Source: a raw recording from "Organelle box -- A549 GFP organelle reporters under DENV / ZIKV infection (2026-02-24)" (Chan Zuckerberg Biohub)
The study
Live A549 human lung adenocarcinoma cells, each well carrying one GFP-tagged organelle marker, were imaged in 3D every 6 h on a spinning-disk confocal, either uninfected (two wells) or with Dengue or Zika virus. The collection allows organelles to be compared across these conditions.

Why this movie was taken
It is one field of an uninfected control well (B4), to be compared with infected wells carrying the same marker. Left: GFP-tagged ATG101, a marker for autophagosome formation sites, as a maximum projection that may not span the cells' whole depth (gamma 0.7; the brightest parts can saturate). Right: the same field in label-free phase, one plane. No channel marks nuclei, membranes or infection. There are only 4 frames, at 0, 6, 12 and 18 h after the first; filming began a few hours after virus was added to the infected wells. Scale 0.352 µm per pixel, each panel about 210 µm wide. Cells can move, divide or detach unseen between frames. Bleaching, drift and focus were not corrected. The field was not chosen for what it shows and may be uneventful.

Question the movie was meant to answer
Without virus, how is the ATG101 signal distributed within cells, and do it, cell shape or cell number change over 18 h?

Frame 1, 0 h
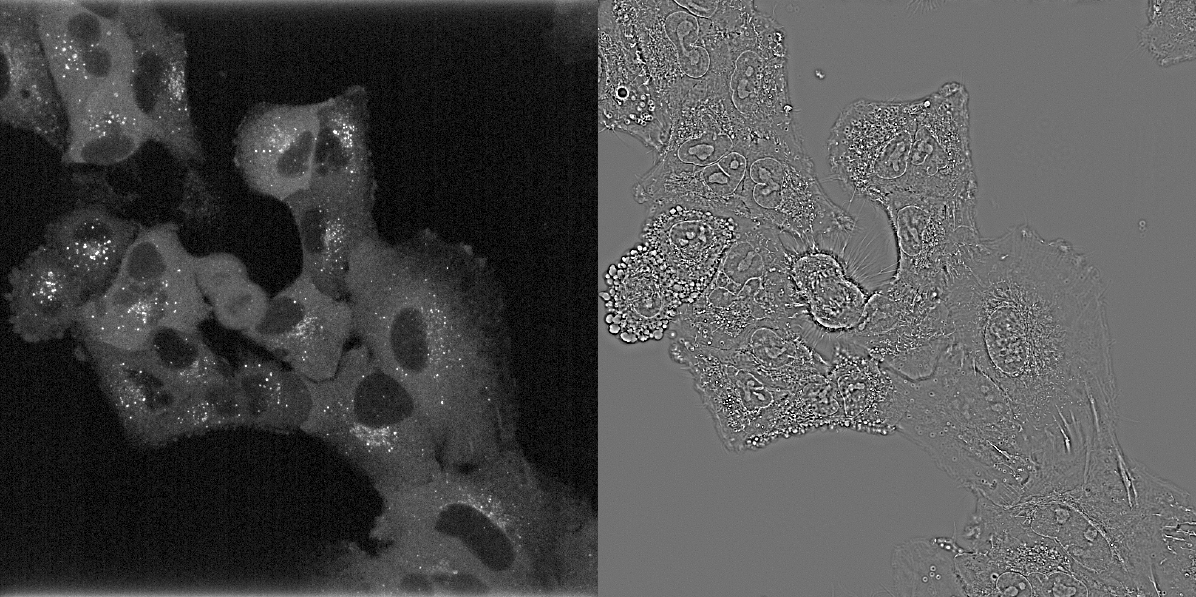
These A549 cells carry GFP on ATG101, which pairs with ATG13 in the ULK1 kinase complex that starts autophagy. From other work, much of this complex stays dispersed in the cytosol when nutrients are plentiful; on activation it gathers at ER-associated sites where autophagosomes form, then leaves within minutes (ATG13, about 3 min; PMC7138195). Six-hourly frames therefore sample the pattern but follow no single site. This uninfected well tests how much that pattern, and the cells themselves, vary without virus.

At the start, most ATG101 is diffuse in the cytoplasm and reduced in the nuclei, while many cells also hold puncta, often clustered beside the nucleus. These probably include basal autophagosome initiation sites, but without a second marker or a flux measurement, aggregates or autofluorescent lysosomes remain possible. Expression varies: at least two cells clear in phase between the upper and central groups are almost without signal.

Those cells bridge what looks like a gap in ATG101, so the population is one ragged sheet, covering roughly half the field, with free edges and room to grow. Some nuclei are already lobed. One cell is in late division, two-lobed and tethered by retraction fibres, with two signal-poor bars, probably separated chromosomes, about 10 µm apart; its ATG101 is nearly all diffuse. ULK1 and ATG13 are diffuse in mitotic cells elsewhere too, though whether autophagy is then suppressed is disputed (PMC7138195, PMC7282624). Two neighbouring cells with beaded, bleb-like margins carry coarse puncta in dim cytoplasm and may be stressed, so even this control population is not uniform.

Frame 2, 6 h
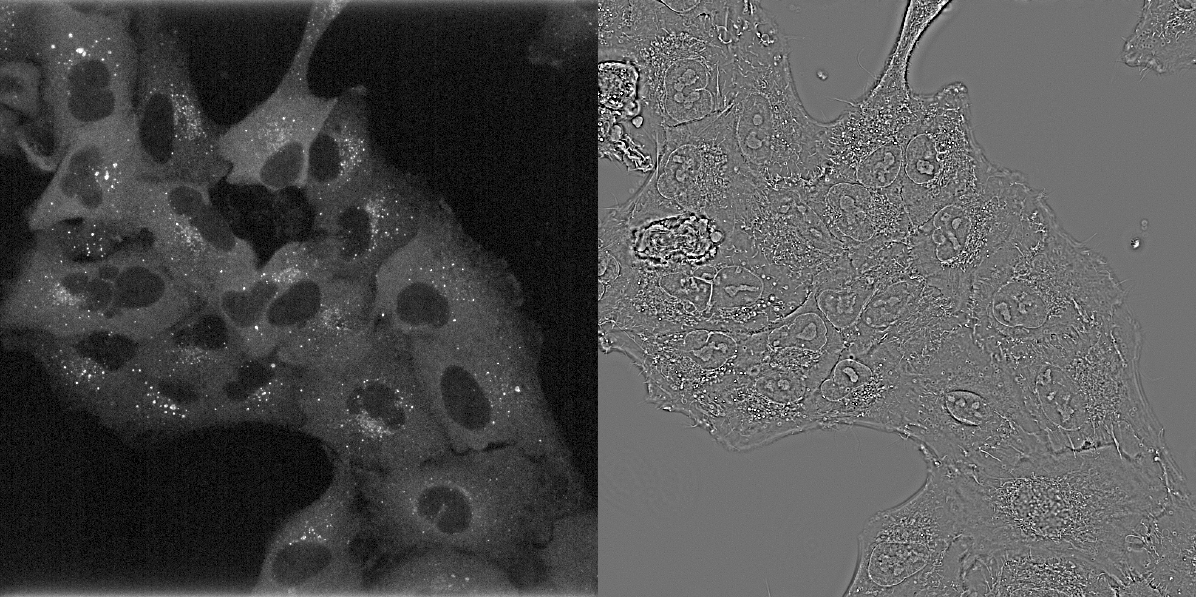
The sheet has broadened and closed its inner notches: cells now cover about 65% of the field, up from just over half, through spreading, migration and probably division, with some open edges left. A long strand now joins the upper margin to cells beyond the field; it could be a process of the bright cell there or a neighbour reaching in. The dividing cell is gone, and paired, flattened cells near its site are probably its daughters, though six hours unseen prevents certain tracing. If so, ATG101 puncta have returned beside their nuclei, as expected after mitosis.

The blebbed pair is no longer recognisable. A shrunken, rough body with dim ATG101 and scattered puncta lies where one stood, supporting the earlier suspicion of stress and suggesting death; its partner may have detached, died or moved. A second such body lies at the upper left, so some death probably occurs without virus.

Elsewhere ATG101 remains mostly diffuse, with perinuclear puncta and no sheet-wide recruitment: puncta per covered area are, if anything, slightly fewer. The weakly expressing cells remain dim, now enclosed by neighbours. Several nuclei look lobed, as some did at the start; in phase the lobes can share one outline, so abnormal earlier divisions explain them better than overlapping cells.

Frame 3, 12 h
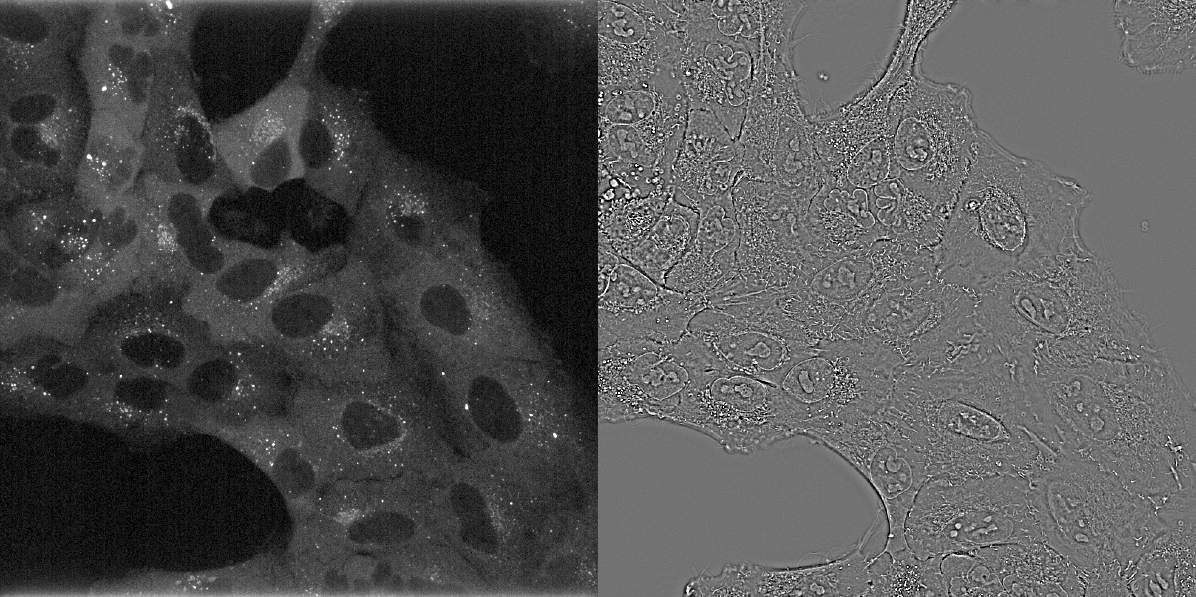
The sheet keeps closing its gaps, now covering about 72% of the field, while ATG101 stays in its basal pattern. Cells now fill the left side, and the lower opening narrows as its margins advance; spreading and migration explain this, with cell division probably contributing. The strand at the upper margin persists, and a clear border now separates it from the bright cell, where ATG101 drops by about half. It is therefore more likely part of another cell spanning the gap than a process of the bright one.

ATG101 is still mainly diffuse and reduced in nuclei. Fine puncta form compact perinuclear clusters in some cells and coarser, scattered spots in others. Cells differ more from each other than the population does between times, so there is no sign of synchronous autophagy induction.

The rough bodies are gone, leaving a patch of refractile vesicles at the left edge. Near one site lies a spread, granular cell with dim ATG101 and coarse puncta; it could be that body respread or a neighbour moving in, so my inference of death is less secure. Two compact, nearly unlabelled cells abut, each with a lobed nucleus. Two such nuclei were already present at the start, so these may be the same cells moved together, and a division is not needed. Lobed nuclei persist in several other cells too, favouring real abnormality over chance overlap.

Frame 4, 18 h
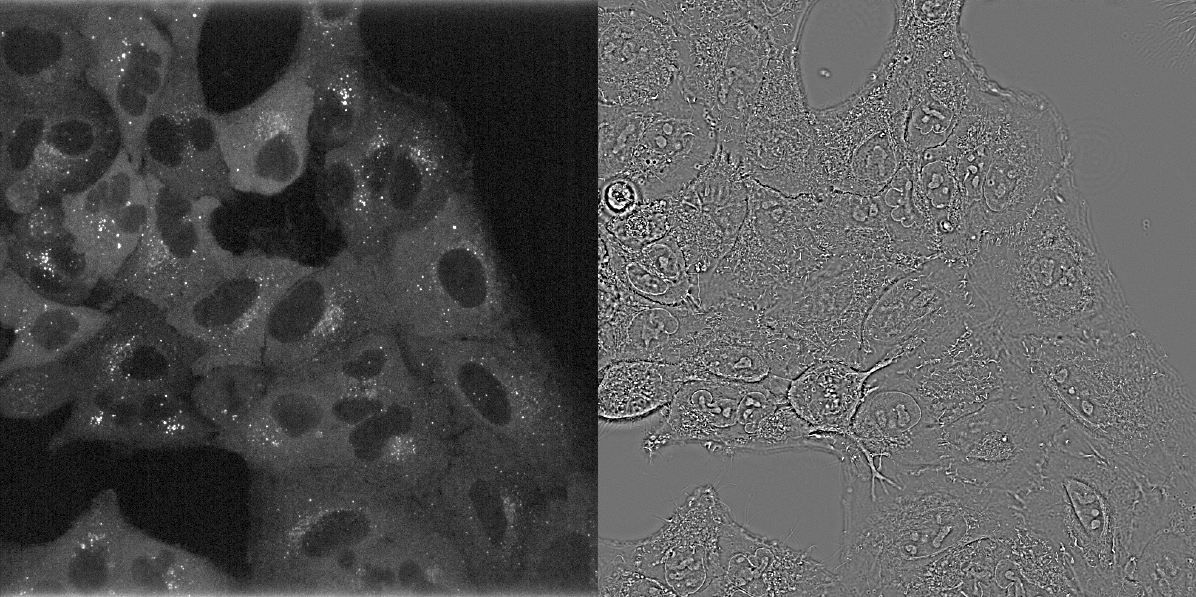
Cells are dividing in the crowded sheet while ATG101 stays in its basal pattern. A dim cell near the lower opening has rounded up, leaving branched retraction fibres. No nuclear outline remains, and a signal-poor bar about 4 by 12 µm crosses its middle, as a metaphase plate would; a flat cell with an intact nucleus lay near there six hours earlier. Its ATG101 is mostly diffuse, apart from a few bright spots at its margin that may belong to a neighbour. At the left edge another rounded cell, with no clear nucleus and only fine, faint puncta, is probably also in or entering mitosis.

Cover reaches about 78% of the field. A cell below the lower opening has pushed a pointed front into it, and the right margin's upper shoulder has advanced, so spreading and migration also continue. The upper strand has become a broad bridge containing a nucleus, which supports a cell spanning the gap. A neighbouring cell at the upper right corner has left, with only fine fibres remaining.

Bright, coarse perinuclear puncta mark a few cells, as at the start, while neighbours keep fine clusters and diffuse cytoplasm. That fits uneven basal initiation, or accumulated aggregates or lysosomes, rather than population-wide induction. The nearly unlabelled cells stay dim, suggesting persistently low expression. A smooth, refractile body about 12 µm wide, with diffuse ATG101, sits by the granular cells; it may be dying, but one frame cannot tell. Without virus, then, cell arrangement changes more than ATG101 distribution. Traffic across the field edges prevents a firm estimate of net growth.

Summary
ATG101 pairs with ATG13 in the ULK1 complex. From other work, this complex is largely cytosolic when nutrients are plentiful and gathers at ER-associated sites to start autophagosomes. These uninfected cells kept that basal arrangement: diffuse cytoplasmic ATG101, reduced in nuclei, with puncta often beside the nucleus.

At 0 h the cells formed one ragged sheet, bridged in part by nearly unlabelled cells. One was finishing division with almost no bright puncta, and two were blebbed. By 6 h the sheet had broadened. The divider was gone, flattened, probable daughters held puncta, and rough bodies suggested some death. By 12 h cells filled the left side and the rough bodies were gone, leaving vesicles and a granular cell near one site, so death remains uncertain. By 18 h a pointed front entered the lower opening, the upper strand was a nucleus-containing bridge, and a few cells carried coarse, bright clusters, as some had at 0 h. A rounded cell with branched retraction fibres was very probably in metaphase, and a second rounded cell was probably mitotic too.

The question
This movie answers it largely. All four frames show ATG101 mainly diffuse, excluded incompletely from nuclei, with perinuclear or scattered puncta varying widely between cells. There is no population-wide shift: typical cell brightness stayed level, and puncta per covered area fell slightly, from about 30 to 26 per 1000 µm², with the brightest falling more. Two other uninfected fields changed in the same direction. Spreading, bleaching or focus could cause that, so it does not show less autophagy. Shape and arrangement change clearly: covered area rises from roughly 53% of the field to 65%, 72% and 78%, and the margins keep remodelling. Nuclei increase by eye from about 25 to about 40, nearly in step with covered area, so more cells spread over more ground. Divisions are visible, but movement across field edges and overlap prevent a growth rate. Without a flux assay, stable puncta do not establish stable autophagy.

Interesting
1. Lobed or clustered nuclei appear in several cells at all four times and in another uninfected field. They could reflect failed cytokinesis, missegregation or multinucleation. I am fairly confident of the shapes, since phase outlines show them, but not their cause. A DNA and nuclear-envelope stain in 3D, with imaging every few minutes through mitosis, would test this.

2. Nearly unlabelled cells persist beside labelled ones, with two nuclei among them at 0 h and two cells abutting at 12 h, and contain few or no bright puncta. This could be stable, perhaps inherited, loss of expression. It also weakly argues against autofluorescence as the source of most puncta. Confidence is moderate for low expression, low for inheritance. Lineage tracking, ATG101 immunostaining and untagged controls would help.

3. The divider at 0 h and the probable metaphase cell at 18 h both have largely diffuse ATG101, as do rounded mitotic cells in another uninfected field, while interphase neighbours hold clusters. Puncta may dissolve in mitosis. ULK1 and ATG13 are diffuse in mitotic cells elsewhere (PMC7282624), but whether autophagy is then repressed (PMC7138195) or continues (PMC7282624) is disputed. Confidence is moderate for the pattern, low for its meaning. Dense time-lapse with DNA, FIP200, LC3 and LAMP1 markers, with and without bafilomycin, would separate initiation from aggregates or lysosomes.

